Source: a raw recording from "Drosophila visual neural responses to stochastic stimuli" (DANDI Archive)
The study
The authors altered ion channel expression in single cell types of the fruit fly motion-detection circuit, to ask how the timing of excitatory and inhibitory inputs relates to the speed tuning of the direction-selective T4 and T5 cells. T4 (light edges) receives excitation from Mi1 and Tm3 and inhibition from Mi4 and CT1.

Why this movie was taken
It belongs to a collection measuring visual responses of manipulated neurons. A living female fly carries RNAi against the glutamate-gated chloride channel (GluCl) in Mi1. Mi1 neurons in the optic lobe express GCaMP6f (brighter when calcium rises), imaged by two-photon at 930 nm. One grayscale fluorescence panel; scale not recorded. The clip is a 59.69 s excerpt (195 frames, each averaging 4 raw frames, about 0.31 s apart), timed by the stated 13 Hz rate; the file's series header says 3 Hz, taken to be an error. Averaging blurs fast changes. Visual stimuli were used in the session, but what was shown during this clip is not stored. Frames appear already motion-corrected, so black margins and jumps can occur; 10 raw frames were moved back. Horizontal stripes or uniform flicker are probably stray stimulus light. Contrast is fixed; bleaching is uncorrected; the view may be rotated or mirrored.

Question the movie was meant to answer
How, if at all, does calcium in GluCl-RNAi Mi1 neurons change over time during a visual stimulation session, and where in the field?

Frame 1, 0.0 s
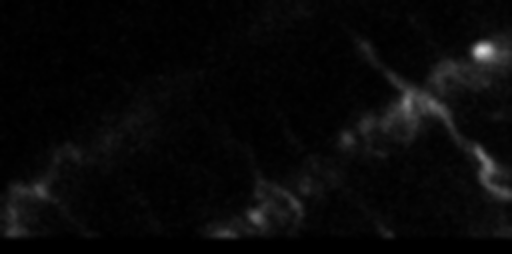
Mi1 neurons repeat once per column across the medulla, each running a thin neurite through the layers and putting out terminal tufts at particular depths. In normal flies they receive glutamate from L1, which is depolarised by darkening. GluCl lets chloride in when glutamate binds, so L1 inhibits Mi1 in the dark; brightening relieves that inhibition, Mi1 depolarises, calcium rises, and Mi1 excites T4. Knocking GluCl down by RNAi should weaken this synapse, but not necessarily the response: in other work, loss or RNAi of GluClα in Mi1 alone left its calcium responses to light flashes close to control, because parallel pathways and the GABA receptor Rdl also shape them [PMC6845231]. Any effect here may therefore be subtle, and how much receptor remains is unknown.

At the start, GCaMP6f outlines only part of the population: a diagonal band of patchy arbors, crossed by one well-filled neurite that gives off fine branches where it meets the band, and a second, fainter band roughly parallel to it. These bands are probably two arbor layers, with the crossing neurite running along the column axis, though the layers cannot be named from this view. Most arbors are dim, and a compact spot beside the stronger band is by far the brightest; it could be a varicosity, a neurite seen end-on or a strongly expressing cell. Brightness mixes expression, focus and calcium, so this frame sets a baseline but cannot show which neurites are active.

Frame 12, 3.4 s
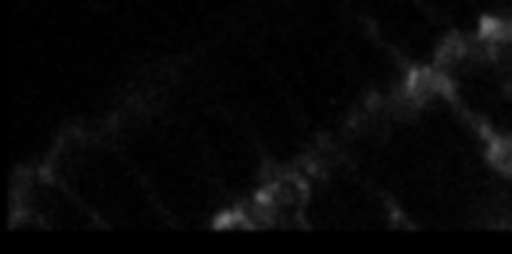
The living fly's brain probably moved at the end of this interval, changing which parts of the Mi1 neurons lie in focus. Between 2.8 and 3.4 s the whole population shifts together, the crossing neurite fades and blurs along its length, and the compact spot loses its sharp outline, while arbors farther down the stronger band stay bright or gain signal. GCaMP6f can decay within a few hundred milliseconds, so the speed alone would allow a calcium fall, but calcium would not displace or blur the neurites.

Before that, the spot and the arbors around the crossing neurite dim at about 0.6 s and brighten again by 2.2 s. A modest shared calcium rise is possible, but their shape changes too, so small focus shifts explain it at least as well.

Fainter neurites now run roughly parallel to the crossing one, supporting the idea that it follows the column axis. No clear response to brightening or darkening can be read yet.

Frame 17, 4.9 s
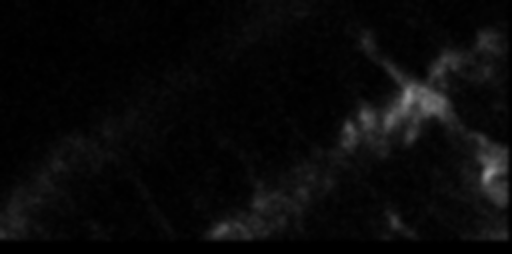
The brain probably keeps moving, carrying different parts of the Mi1 population through focus. The crossing neurite sharpens at 3.7 s, then its arbors smear and double at 4.0 s, as expected when frames from different positions are averaged. Afterwards its branches at the stronger band resolve into short fingers, while arbors farther down the band lose the detail and bright spots they had at 3.4 s.

From 4.3 to 4.9 s, this arbor and the swelling farther along the neurite brighten while keeping much of their shape, and the lower band changes little. This is a better candidate for a local calcium rise than the earlier changes. However, the neurite and neighbouring tufts also come into view, so refocusing may explain much of it.

The two bands and that swelling could be three arbor levels; Mi1 is known to branch in M1, M5 and M9–10, but this match is a guess.

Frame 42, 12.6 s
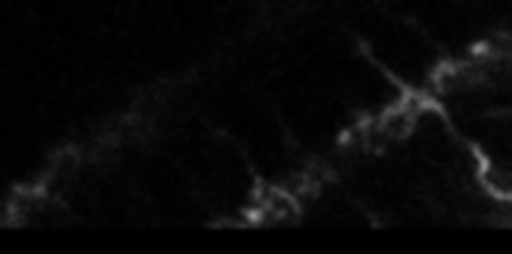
The moving brain now brings several Mi1 neurons into focus in turn, and their repeated form shows the columnar plan. At 6.2 s a neurite at the far end of the stronger band is briefly bright and sharp, entering the band and opening into a tuft of curved branches, several columns from the crossing neuron. This far-end tuft has dimmed again by 7 s. The crossing neuron's "swelling" sharpens into a smooth, hooked neurite, which weakens my guess of a third arbor level there.

Similar views recur, allowing fairer comparisons. The crossing neuron's arbor is much dimmer at 10.2 s than in the similarly blurred view at 4.9 s, strengthening the case for raised calcium then. Likewise, the compact swellings beside it are bright at 7.4 and 8.6 s but weak at 12.6 s, although the branching matches 7.4 s closely, while a swelling of the far-end tuft stays bright. Local calcium falls in some Mi1 terminals are therefore plausible, perhaps as different columns see different light levels, though slight refocusing remains possible and any GluCl effect cannot be judged without controls.

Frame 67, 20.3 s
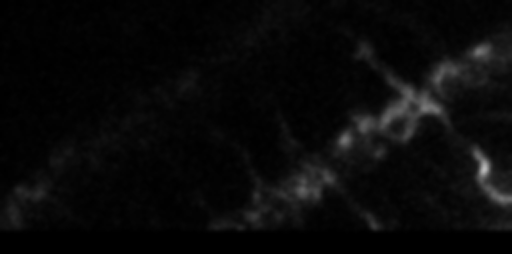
The Mi1 neurons hold steadier now, so brightness can be compared with less displacement, and distant columns do not rise and fall together. The crossing neuron dims along its arbor and hooked neurite by 16.6 s, while the compact swellings beside it stay bright. It has brightened again along the same parts by 17.8 s and stays fairly bright to 20.3 s. A calcium dip and recovery in one cell would look like this, and because Mi1 cells sample different points in visual space, their timing can differ. However, the thin stretch between arbor and hook stands out no more clearly when both ends brighten, so tilt or refocusing probably contributes.

Farther along the band, a second column's tuft, between the crossing neuron and the far-end one, roughly doubles in brightness by 16.0 s, dims, peaks again at 17.8 s, fades by 18.5–19.1 s and returns at 20.3 s. Its neurite appears and fades with it, which favours focus but does not exclude calcium. The far-end tuft's bright swelling is already weaker at 13.8 s, so its earlier brightness was not lasting. Without stimulus timing, none of this can be assigned to light, dark or GluCl loss.

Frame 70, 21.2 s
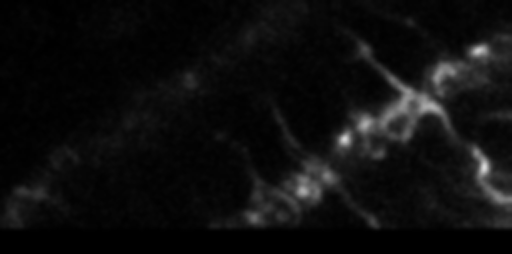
Several Mi1 columns now brighten together, unlike the unsynchronised changes before, and a shared calcium rise is about as plausible as a return to focus. Between 20.3 and 20.6 s the crossing neuron's arbor, upper neurite and hook, the compact swellings beside it, the second column and the far-end tuft all gain roughly a third to a half or more within one averaged frame, and without displacement. Most of that gain is held to 21.2 s. The thin stretch joining arbor to hook more than doubles its contrast, and faint neurites of other columns become continuous lines entering their tufts. That extra gain in thin processes is more than the arbor shows, so better focus probably contributes. A step in laser power would also brighten everything at once, and cannot be excluded.

Timing within the rise is staggered. The crossing arbor is brightest at 20.6 s, whereas the curved neighbouring tuft and the swellings of the second column are brightest at 21.2 s. Columns sampling different points in space could receive light changes at different moments, but a slow tilt would also bring tufts into focus in turn. The fainter band changes little.

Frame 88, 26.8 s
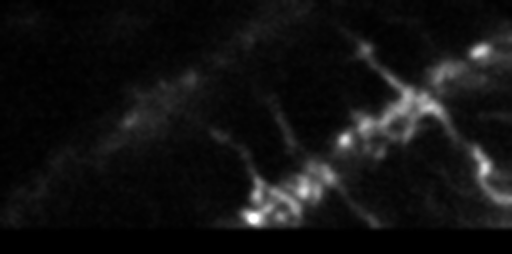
Calcium probably rises in two Mi1 columns in quick succession, and the far-end column gives the best candidate so far. The crossing neuron and the curved tuft beyond it dim by 25.8 s. Then at 26.2 s the crossing neuron's arbor, hook and upper neurite jump by about a third to three-quarters in one averaged frame and end above their 21.2 s level, keeping their shape. The far-end tuft is faint but in place until 25.8 s and climbs more gradually, so that by 26.8 s its swelling is about three times brighter and its curved branches and neurite about double, while the second column's tuft beside it changes little.

A patch of the fainter band, roughly where the far-end neurite is heading, brightens too. This fits depolarisation spreading through one cell with arbors in two layers, although the link between neurite and patch is not continuous. It also weakens my earlier argument that a neurite brightening with its tuft favours focus.

Faint horizontal stripes, probably stray stimulus light, first appear at 26.8 s. The stimulus display may have come on then, but both rises had begun about half a second earlier, so that light did not obviously trigger them. Tilt may still contribute, because the second column's neurite becomes less distinct as the far-end one sharpens.

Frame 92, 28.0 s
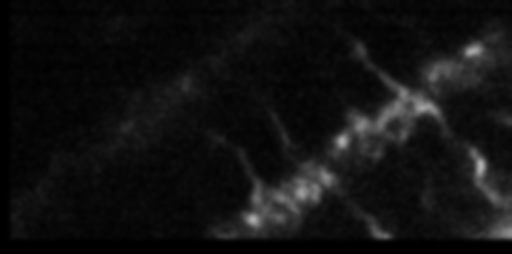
The far-end Mi1 column loses its raised signal first, as expected if its calcium is falling. Its swelling and curved branches stay bright to 27.1 s and then dim by 27.4 s, while the second column's tuft and the crossing neuron's hook change less. The fainter-band patch fades with them, which fits two arbors of one cell, and GCaMP6f can decay this fast. Focus remains a rival: as this column's neurite weakens at 27.4 s, the second column's neurite briefly lengthens toward the fainter band.

The visual input probably changes here too. Cell-free tissue roughly doubles its low background by 27.1 s and stays raised, with regular horizontal stripes, as expected if the stimulus display has come on at a steady level. The background stays up while the far-end tuft falls, so it does not produce the tuft's signal. If this is the display, the column's calcium is falling under steady light.

By 28.0 s nearly all columns have dimmed and blurred. The field shifts too, and the compact spot changes shape, so brain motion and frame averaging probably explain most of this later loss rather than a shared calcium fall.

The shift also uncovers a thicker stretch on the second neurite, beyond its thin segment, resembling the crossing neuron's hook. Both Mi1 cells may therefore thicken at a similar depth; this is newly visible anatomy, not activity.

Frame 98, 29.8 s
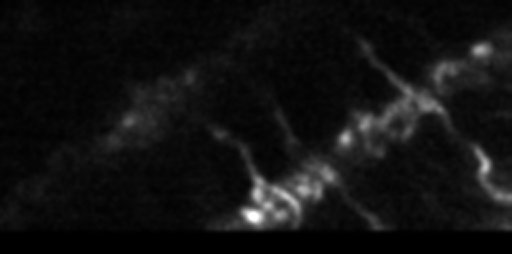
The far-end Mi1 column probably undergoes a second calcium rise, strengthening the case made at 26.8 s. It dims further by 28.3 s and stays weak through 28.9 s, even as the crossing neuron's arbor regains its outline, so the low signal is not just the field-wide blur. After a slight recovery at 29.2 s, its swelling, curved branches and neurite brighten sharply by 29.5 s and stay bright at 29.8 s. The branches were already visible in place, and the second column's tuft and crossing neuron change far less.

The fainter-band patch rises with this tuft again, making it more likely that both are arbors of one cell, though their connection is still incomplete. Some refocusing may add to the crisper branches.

The two bright phases, roughly 2.5–3 s apart, could reflect repeated brightening in this column's part of visual space. If so, this Mi1 cell still responds despite the RNAi, but the stimulus is unknown and two events do not establish a rhythm.

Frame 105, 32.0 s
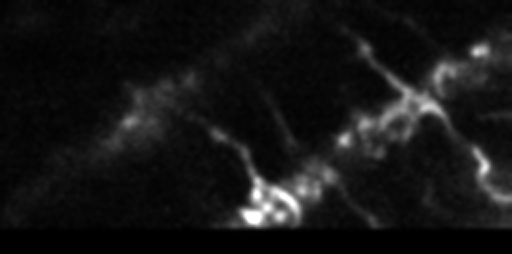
The far-end Mi1 column holds its raised signal and climbs further, so its calcium probably stays high rather than decaying. Its swelling, neurite base and curved branches brighten again by 30.5 s and remain bright to 32.0 s, already outlasting the first bright phase. This weakens the idea of evenly repeated responses; sustained light in this part of visual space or continued input could hold Mi1 depolarised. The striped stray light, probably from the display, stays on at about the same level until the last moment, which fits a held input. The second column's tuft beside it stays almost level, so a field-wide gain in brightness is not the cause, though a slow tilt could still favour one tuft over the other.

From 30.8 to 31.7 s this column's neurite can be followed almost to the fainter-band patch, which also stays raised, strengthening the view that one Mi1 cell feeds both arbors.

The crossing neuron brightens from 31.4 s, but its branches sharpen and other faint neurites appear around it by 32.0 s, so refocusing probably explains much of that gain.

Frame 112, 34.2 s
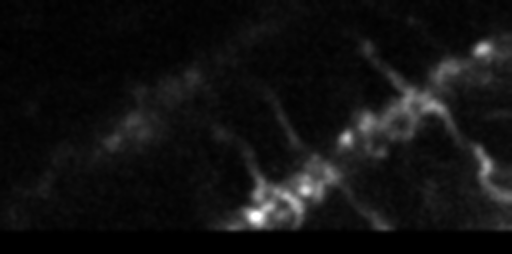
The far-end Mi1 column is probably losing its raised calcium, and its fall begins as the visual input appears to change. The regular stripes of stray light vanish at 32.0–32.6 s and, by about 33 s, the background flickers irregularly instead, as if a steady display had switched to a fluctuating one. Over the same half second the column's curved branches, neurite base and outer neurite lose roughly a quarter to a third of their signal, partly recover at 33.2 s, then fade through 34.2 s, leaving one compact swelling still bright. This uneven fall is slower than GCaMP6f's own decay, so if it is calcium, input to this cell is probably waning rather than stopping abruptly. The fainter-band patch loses its bright spot over the same interval, again as expected if one cell feeds both arbors. One coincidence cannot prove that the light change caused the fall.

The second column's tuft holds steady and its neurite becomes clearer on both sides of the stronger band while the far-end neurite blurs. That exchange suggests a slow tilt, and means part of the earlier sustained brightness may also have been favourable focus. The crossing neuron fades slightly and softens by 34.2 s, so it gives no separate evidence of a calcium change.

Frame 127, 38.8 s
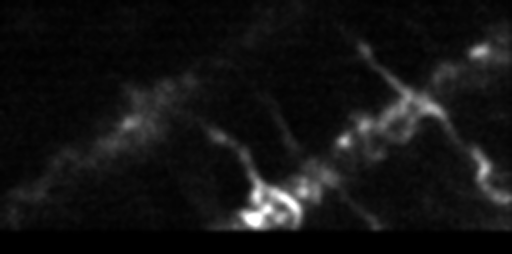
The far-end Mi1 column enters a third bright phase with an abrupt onset, probably from raised calcium with some tilt. Its compact swelling gains modestly by 35.7–36.3 s, but the branches stay low. After a brief dip shared by most columns at 36.9 s, the curved branches and neurite base gain about a third and the outer neurite nearly doubles in one averaged frame, by 37.2 s, and all level off by about 38.2 s in essentially the same places. The crossing neuron recovers its own loss only by 38.2 s and by less, which argues against a uniform rise.

The regular stripes of stray light return at 36.9–37.2 s, just as this column rises. This is the reverse of 32 s, when the stripes vanished and it fell, so a response to the display is now more plausible. Depolarisation by a light change could raise Mi1 calcium this fast, but what this column saw is unknown.

The outer neurite shows a small swelling on its way to the fainter band, where a bright spot strengthens with the tuft by 37.2 s, again fitting one cell with two arbors. However, the fainter band gains signal somewhat beyond that spot, and the second column's tuft and neurite fade by 38.8 s, so changing focus remains a rival.

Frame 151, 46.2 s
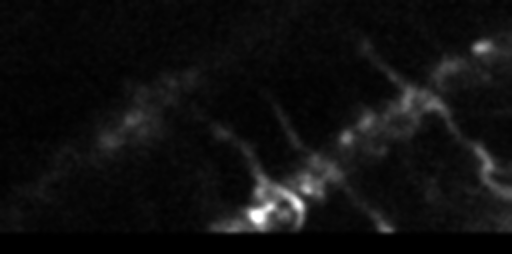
The far-end Mi1 column sustains its third bright phase for several seconds and then declines, probably through waning calcium combined with slow tilt. Its swelling, neurite base and branches stay bright to 42.5 s with only a slow fall; the branches and outer neurite then fade through 46.2 s, while the compact swelling remains bright. The fade follows another change in the stray light, whose regular stripes give way to irregular flicker at about 42 s, but it is slower than the fall at 32 s. Calcium could persist longer in the swelling, but high expression or better focus would also keep it bright. In the fainter band, the original spot fades with this tuft, while a second spot beside it keeps its level and so stands out from 43.7 s. That second spot probably belongs to another cell, and the first still looks like the far-end cell's other arbor.

The crossing neuron also loses signal after 42.5 s: its arbor and hook fall by about a quarter to a third, and its looped branches lose their outline as its thin stretch joins the hook more continuously. The second column's neurite sharpens on both sides of the stronger band, so tilt is clear here.

Beyond the crossing neuron, a tuft and its neighbouring compact swelling brighten by 42.5–43.7 s, then fade by 46.2 s. This could be a brief calcium rise in another column, but a newly visible neurite above them at 43.7 s keeps refocusing a strong alternative.

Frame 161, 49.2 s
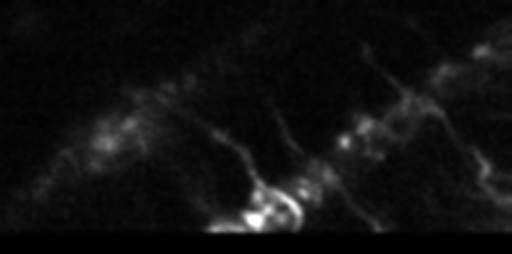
Another Mi1 column, beyond the far-end one, comes into view as the brain tilts, probably with raised calcium too. From 48.0 s its arbor brightens at the cut edge of the field, beside the far-end tuft, and a faint neurite leaves it toward the fainter band. The fainter band gains at the same time, but mostly at the second spot and its surroundings, which roughly double by 48.6 s, while the first spot gains less. Another fine process appears farther along that band, so focus probably contributes.

The fainter band therefore holds at least two neighbouring arbors. The new neurite points to the second spot, which rises with the edge arbor; the far-end cell's neurite, now sharper, reaches the side of the patch nearer the second column, and the first spot has followed its tuft throughout. Each Mi1 cell thus appears to feed its own pair of arbors, side by side with its neighbour, as one-per-column cells should.

The regular stripes of stray light are back from about 47 s, about a second before this arbor brightens. The far-end tuft itself stays bright with little change, so its decline has paused. The second column's tuft and neurite fade modestly. The crossing neuron dims and blurs at 47.7 s, then only partly recovers, while the swellings beside it brighten; such mixed changes fit tilt better than a shared calcium signal.

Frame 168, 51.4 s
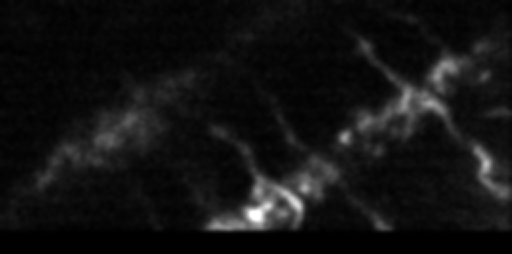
The crossing Mi1 neuron brightens along its whole visible length, so a cell-wide calcium rise is plausible, although refocusing clearly contributes. It gains a little by 50.5 s and softens at 50.8 s, when much of the population dims, probably with brief motion. Over the next 0.6 s its arbor, thin stretch, hook and upper neurite all rise to about one and a half times to twice their 49.2 s level. GCaMP6f can rise this fast, and here the thin stretch gains with both ends, unlike at 17.8 s, which suits depolarisation spreading through one cell. The striped stray light does not change at this moment, so no switch of the whole display explains the rise.

The column beyond it also brightens from 50.5 s, but its tuft resolves into a curved branch while the bright swelling farther along fades and new fine processes appear. That turnover points to tilt bringing different parts of these cells into focus. The swellings on the crossing neuron's other side dip at 50.8 s and only regain about their 49.2 s level, and the fainter-band patch loses its distinct spots. The far-end tuft remains bright with only slight fading, so the columns show no uniform calcium rise.

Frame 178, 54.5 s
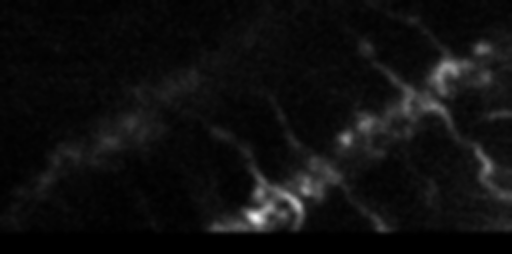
Most of the visible Mi1 columns brighten to about 52.0 s and then lose signal together, so a shared calcium rise and fall, perhaps from a light change across the visual field, is more plausible here than earlier. The loss starts as the regular stripes of stray light give way to irregular flicker at 52.0–52.6 s, a third such switch after those near 32 and 42 s; the rise before it had no matching switch. The crossing neuron's arbor and hook and the curved branch of the column beyond it gain most, then fade unevenly through 54.5 s. The far-end tuft stays bright longer, declining slowly and dimming clearly only by 54.5 s, together with its fainter-band patch.

Rocking of the brain still explains part of this. The compact swelling of the column beyond is bright at 52.3–52.9 s, weak at 53.5–53.8 s and partly back at 54.5 s, while the crossing neuron's upper neurite does roughly the opposite, as expected if they lie at different depths. The swellings between the crossing neuron and second column remain distinct at 54.5 s, so the loss is not uniform, and the cell-wide rise suggested at 51.4 s was brief at best.

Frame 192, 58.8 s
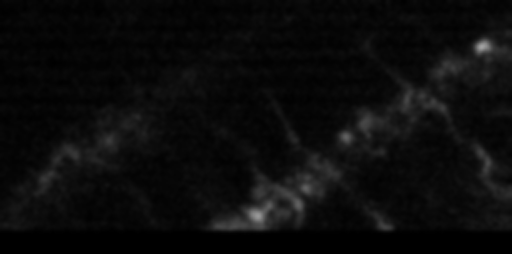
The Mi1 columns end mostly dimmer, consistent with a further fall in shared calcium, but the path is uneven and tilt still contributes. Most columns of the stronger band dip together at 55.7 s, and within 0.6 s the crossing neuron's arbor and hook nearly double again, as do the compact swellings beside it. The flickering stray light also has a dark moment at 55.1 s and is back by 55.7 s, the order expected if darkening lowers Mi1 calcium and brightening restores it, but one such match is weak evidence and the field moves slightly too. The crossing neuron holds to 58.2 s, then dims along its arbor, thin stretch and hook by 58.8 s while staying in place. GCaMP6f can decay this fast. The far-end tuft does not share the rebound: it stays fairly bright to 56.6 s, is dim at 57.2 s and only partly recovered at 58.2 s as its neurite fades, so there is no single common decline.

In the column beyond the crossing neuron, the curved branch fades as its compact swelling becomes one of the brightest structures at 58.8 s. The fainter band gains distinct spots at 58.2 s. Refocusing explains this opposition best, though a local calcium rise is possible.

Regular stripes of stray light replace the flicker again from 57.2 s. The far-end tuft gains modestly by 58.2 s, but the population as a whole does not rise with them.

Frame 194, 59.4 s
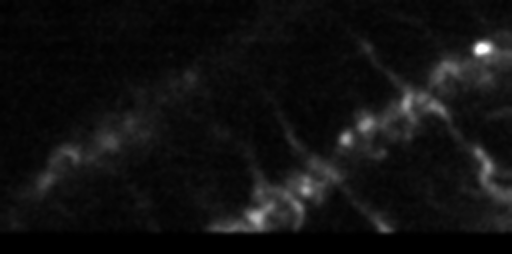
Several Mi1 columns recover quickly from the dim state at 58.8 s, so a brief shared calcium rise is plausible, though refocusing probably adds to it. The crossing neuron's arbor, thin stretch, hook and upper neurite all brighten over 0.6 s with little displacement, as depolarisation spreading through one cell would produce, and the second column and the swellings between the two gain as well. The crossing neuron's branches and upper neurite also sharpen, which calcium alone would not explain. In the column beyond, the compact swelling and curved branch now both nearly double, so the opposition that favoured refocusing at 58.8 s does not hold here.

The far-end tuft rises by 59.1 s but falls by 59.4 s while the crossing neuron keeps gaining. Its fainter-band patch rises and falls with it, again as two arbors of one cell should. Columns seeing different light changes, or a continuing tilt, could cause the difference between cells. The rapid recovery shows that the dimming at 58.8 s was transient rather than a lasting decline or bleaching. The striped stray light stays on throughout, so no switch of the whole display marks this recovery. Without stimulus records or controls, the effect of GluCl loss remains undetermined.

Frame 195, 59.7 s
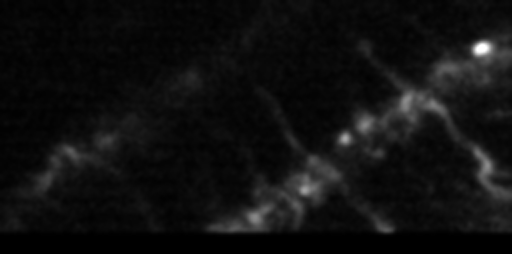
The population ends the clip with its columns changing in opposite directions, which fits slow tilt better than a shared calcium change. The far-end Mi1 tuft keeps losing signal: its swelling and curved branches dim further in place, its neurite almost disappears, and its fainter-band patch falls with it. Falling calcium in that cell is possible, but the second column's neurite simultaneously lengthens toward the fainter band, the same exchange seen at 27.4 and 34.2 s.

The crossing neuron's thin stretch now brightens and joins arbor to hook continuously, while its arbor and upper neurite change little. A calcium rise confined to that stretch is less likely than refocusing, so part of the recovery at 59.4 s was probably focus too. The curved branch beyond it fades slightly.

Across the clip, the far-end column's repeated bright phases remain the best candidates for local Mi1 calcium signals, and two of their abrupt changes, near 32 and 37 s, coincide with switches in the stray display light. Without a stimulus record or control flies, they cannot show what GluCl loss changes.

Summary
Mi1 neurons repeat once per column, each sending a neurite through arbor layers. In normal flies, darkening drives L1 to release glutamate, and GluCl lets it inhibit Mi1; brightening lifts that inhibition, so Mi1 calcium rises and Mi1 excites T4. GluCl RNAi should weaken this synapse, but in other work Mi1-specific loss of GluClα left flash responses close to control [PMC6845231].

Brain movement dominated the first 5 s and recurred later. Distant columns changed independently until 20.3 s, when nearly all brightened together within 0.3 s, and much of the stronger band stayed brighter for the next 20 s or more. The crossing neuron jumped at 26.2 s as the far-end tuft began to rise. That tuft peaked near 27 s, dimmed to 28.9 s, rose abruptly at 29.5 s, fell at 32 s and rose abruptly again at 37.2 s. It peaked near 38–40 s, stayed fairly bright beyond 51 s and was dim by 59.7 s. The crossing neuron gained signal around 51–52 s, then fell unevenly, with a shared dip and rebound at 55.7–56.3 s and a quick partial recovery at 59.4 s. Calcium probably contributed to some changes, but slow tilt contributed throughout.

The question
The movie answers this partly. GCaMP6f signal changes over time, most convincingly in the far-end column. The crossing neuron has nearly the same shape and only slightly different brightness at 21.2 and 32.0 s, yet the far-end tuft is dim in the first and very bright in the second, so neither a global gain change nor a whole-field focus shift explains it. Tilt along the band could contribute.

Stray light gives a rough stimulus clock. No display light is detectable before 26.8 s. Regular stripes then last to about 32 s and alternate with irregular flicker about every 5 s, returning near 37, 47 and 57 s. The same 10 s cycle appears in the four other recordings examined. The far-end column falls at the 32 s switch and rises at the 37 s switch, which supports a visual response. But its first rise began about half a second before the stripes, its 29.5 s rise came during steady stripes, and the later switches brought slower changes or none. In another fly of this genotype, and in one with para RNAi, average Mi1 signal was about twice as high in the striped as in the late flickering phase; in an eag-manipulated fly it was lower in the later striped phase. No unmanipulated control was available, so GluCl's effect cannot be judged.

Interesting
1. The far-end Mi1 column stays bright for seconds, with abrupt onsets at 29.5 and 37.2 s, the second matching a switch in display light. If this is calcium, its input may be sustained; other work found a sustained component in control Mi1 light responses too [PMC6845231], so weakened inhibition is not required. Low to moderate confidence. Test with logged stimuli, volumetric imaging, a calcium-insensitive red marker and RNAi controls.

2. The fainter band appears to hold the second arbors of individual Mi1 cells. From 21 s on, the far-end tuft, its neurite and the nearest patch rise and fall together, while the column at the cut edge does the same with a neighbouring patch. This suggests depolarisation shared across two layers of one cell, cell by cell. Moderate confidence for the anatomy; lower for calcium, since tilt could bring one column's parts into focus together. Label single Mi1 cells and image both layers at once.

3. The crossing and second neurites both become thicker beyond a thin stretch on the same side of the stronger band. This may be a layer-specific feature of Mi1, such as a site of synapses or mitochondria, or just the neurite's path through focus. Low confidence. Test with z-stacks of sparsely labelled cells, layer and synapse markers, and the fly connectome.

